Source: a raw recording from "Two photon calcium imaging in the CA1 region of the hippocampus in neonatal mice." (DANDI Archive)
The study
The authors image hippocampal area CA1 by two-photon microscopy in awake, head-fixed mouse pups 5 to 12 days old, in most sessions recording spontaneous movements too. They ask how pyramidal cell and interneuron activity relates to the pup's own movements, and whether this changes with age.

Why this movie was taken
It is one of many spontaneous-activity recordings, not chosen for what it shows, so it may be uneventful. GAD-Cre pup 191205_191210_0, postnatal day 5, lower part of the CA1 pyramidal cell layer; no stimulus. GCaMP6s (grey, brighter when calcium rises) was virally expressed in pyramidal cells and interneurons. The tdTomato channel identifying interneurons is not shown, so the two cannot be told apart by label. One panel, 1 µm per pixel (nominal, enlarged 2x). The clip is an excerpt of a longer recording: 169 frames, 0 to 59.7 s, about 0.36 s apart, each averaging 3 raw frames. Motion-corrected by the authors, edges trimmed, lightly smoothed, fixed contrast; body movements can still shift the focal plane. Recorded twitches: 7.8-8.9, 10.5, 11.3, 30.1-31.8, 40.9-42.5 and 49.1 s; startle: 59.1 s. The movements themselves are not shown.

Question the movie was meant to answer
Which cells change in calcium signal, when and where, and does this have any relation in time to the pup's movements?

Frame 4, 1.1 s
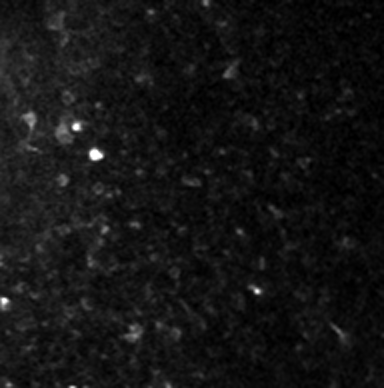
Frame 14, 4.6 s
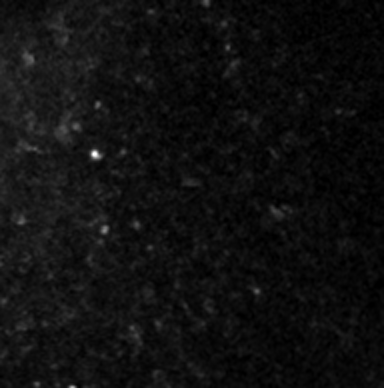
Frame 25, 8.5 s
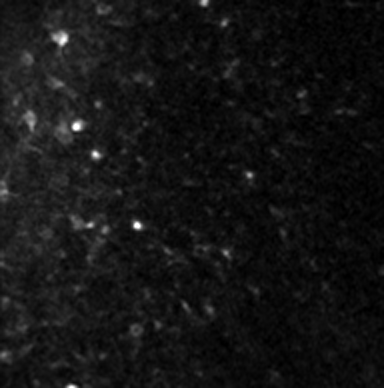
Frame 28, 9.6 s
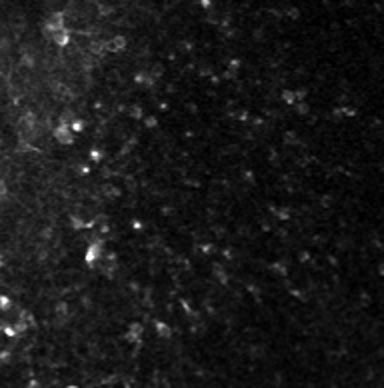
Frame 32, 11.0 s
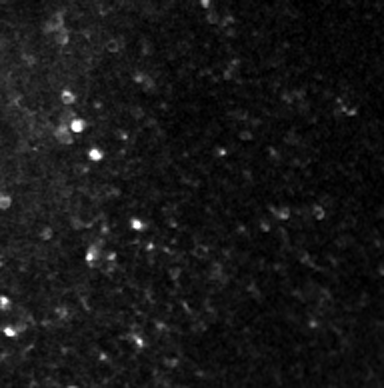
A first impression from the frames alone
A cell that ignites as shared activations wane, with a variable delay, and misses the largest burst. Seen: the soma surges at 0.4, 10.3, 35.2, 44.4 and 51.5 s, each time at or past the peak of a shared activation, and stays bright for seconds. It stays low through the 31-33 s burst, the broadest of the clip, and ignites only once that has largely decayed, about 5 s after movement onset against about 2.4-3.5 s after the other twitches. It shows no new surge after the small groups at 18.5-19.2 or 23.1-23.8 s and fades to its dimmest near 27-29 s. Inference: a delay that is longest after the largest burst fits release from inhibition or recovery from depression better than a fixed sensory latency. Few events, display saturation and an overlapping profile at 31-33 s limit this.

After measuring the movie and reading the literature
One neuron skips big burst, lights up later
In one minute of film from one newborn mouse's hippocampus, one bright cell stayed nearly silent in the largest of four main bursts, as did 54 of 114 active spots, then lit up 3.5 seconds after its peak; whether the delay means anything, and its cause, are untested.

The tests that would decide the mechanism cannot be run here: surge timing over the whole session, the red interneuron channel, and voltage during bursts. What follows is one cell in one minute.

At postnatal day 5, CA1 bursts tend to follow the pup's twitches. The claim is that one bright cell ignites as its neighbours fall silent, latest after the largest burst.

The timing is real. With the gamma inverted and saturation masked, the soma surges at 0.4, 10.3, 35.2, 44.4 and 51.5 s, with steps at 11.4 and 13.5 s. While the field peaks at 32 s, the target's unsaturated lobe stays at 465-568 units, as before, then exceeds 2500 at 35.5 s. A separate profile just above it brightens instead. A small core rise remains unexplained. The cell skips 2 of 4 main bursts and partly joins the other 2. Two thin processes brighten with its surges but not above background in the largest burst, suggesting a multipolar neuron; its class is inferred.

Could processing have made this? Averaging three raw frames blurs onsets by about 0.36 s, not 3.5 s. It is a single plane, not a projection. Shift is within 0.3 px in frames checked and no frame repeats; focal shifts cannot be wholly excluded. Excerpting matters most: 507 of 12,500 raw frames leave few events, and the first surge has no visible preceding burst.

Is the delay more than chance? The evidence is mixed. Falling-phase onsets are not above shifts (p = 0.14 to 0.30). Clustering after peaks is nominally above chance with the window scanned (p = 0.024 for six surges, 0.036 for four bouts), but peaks were listed by hand and the cell was picked by eye from a field of 208 ROIs. Delay against burst size gives rho 0.8, p = 0.2, n = 4, falling to 0.2 from movement end.

Skipping the largest burst is ordinary: 54 of 114 ROIs did, including 8 of 20 bright ones. Similar ROIs elsewhere, one in each of 3 of 5 movies, are not above chance, though the detector handles saturated cells poorly. Cells starting alongside it at 35 s do not beat chance.

The source paper, where read, gives population averages and no such cell. Graf et al. (PMC9762703) report near-random recruitment of neonatal CA1 cells, the simplest account; what is left as new is one example. Release or recovery is conceivable from CA3 afterhyperpolarisations (PMC5487389) but untested.

Verdict: observation confirmed; the mechanism cannot be told.

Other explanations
1. Release from inhibition or recovery from depression, later after bigger bursts. About 17%. For: nominal post-peak clustering (p 0.024-0.036); longest delay (3.55 s) after the largest burst; rho 0.8 with burst size from peak or movement onset. Against: n = 4, p = 0.2, and rho 0.2 from movement end; 0.6, p = 0.28 with five bursts; no dip in the lobe during the burst; surges at 10.3, 11.4 and 13.5 s show no refractory pattern. The decisive test, membrane voltage during bursts, cannot be run.

2. Small late-firing group with a shared input. About 13%. For: (123,31), (331,9) and (191,118) start within the same 0.8 s at 35.0-35.8 s; (331,9) again at 44.4 s and (123,31) at 13.5 s. Against: best onset correlation p = 0.45 under shifts, and its pixel (114,22) probably lies on the target's own process.

3. Fixed latency to twitches. About 6%. Against: 2.4-5.1 s spread from movement onset.

4. Saturation, overlap or focus artefact. About 4%. Overlap is real but the unsaturated lobe shows the skip; a focal shift cannot be ruled out frame by frame, though the lobe stays level.

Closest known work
Nearest opened: PMC9762703 (Graf et al. 2022; by keyword). Same: two-photon calcium imaging of neonatal CA1 in vivo; bursts recruit pyramidal cells in a virtually random manner. Differs: no late-firing cell in the passages read. Left as new: only one example of a cell skipping the largest burst and surging afterwards, with its processes.

PMC9363116 (Dard et al. 2022; source, opened in part). Same dataset; population averages around movement.

PMC5487389 (opened by keyword). Slice CA3: afterhyperpolarisation after giant depolarising potentials, also in cells silent during them. Relevant to rival 1; other area and method, no delayed firing found in the passages read.

PMC7486410 (Bocchio et al. 2020; opened by keyword). 8/9 early-born CA1 GABA cells recruited by synchronous events in vivo, unlike the target in the largest burst; adult, locomotion-related.

PMC11934222 (not opened; abstract opening). A minority of rat frontal cortical neurons anticorrelated in nonREM sleep.

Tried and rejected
Fringe-pixel trace: no usable pixels, replaced by a masked fit. Burst-time profile above the soma as the target's dendrite active without its soma: the more distal upward process did not rise (+11 and -17 units, noise 21-32), so a neighbour is more likely. Late co-active group: not above shift null. Ranking the target among automatic ROIs: failed, saturation hid its onsets. A class of similar cells in other movies: at or below null. Cannot be run here: full-session surge timing, tdTomato identity, voltage or inhibition during bursts. Eight literature searches gave no direct match.

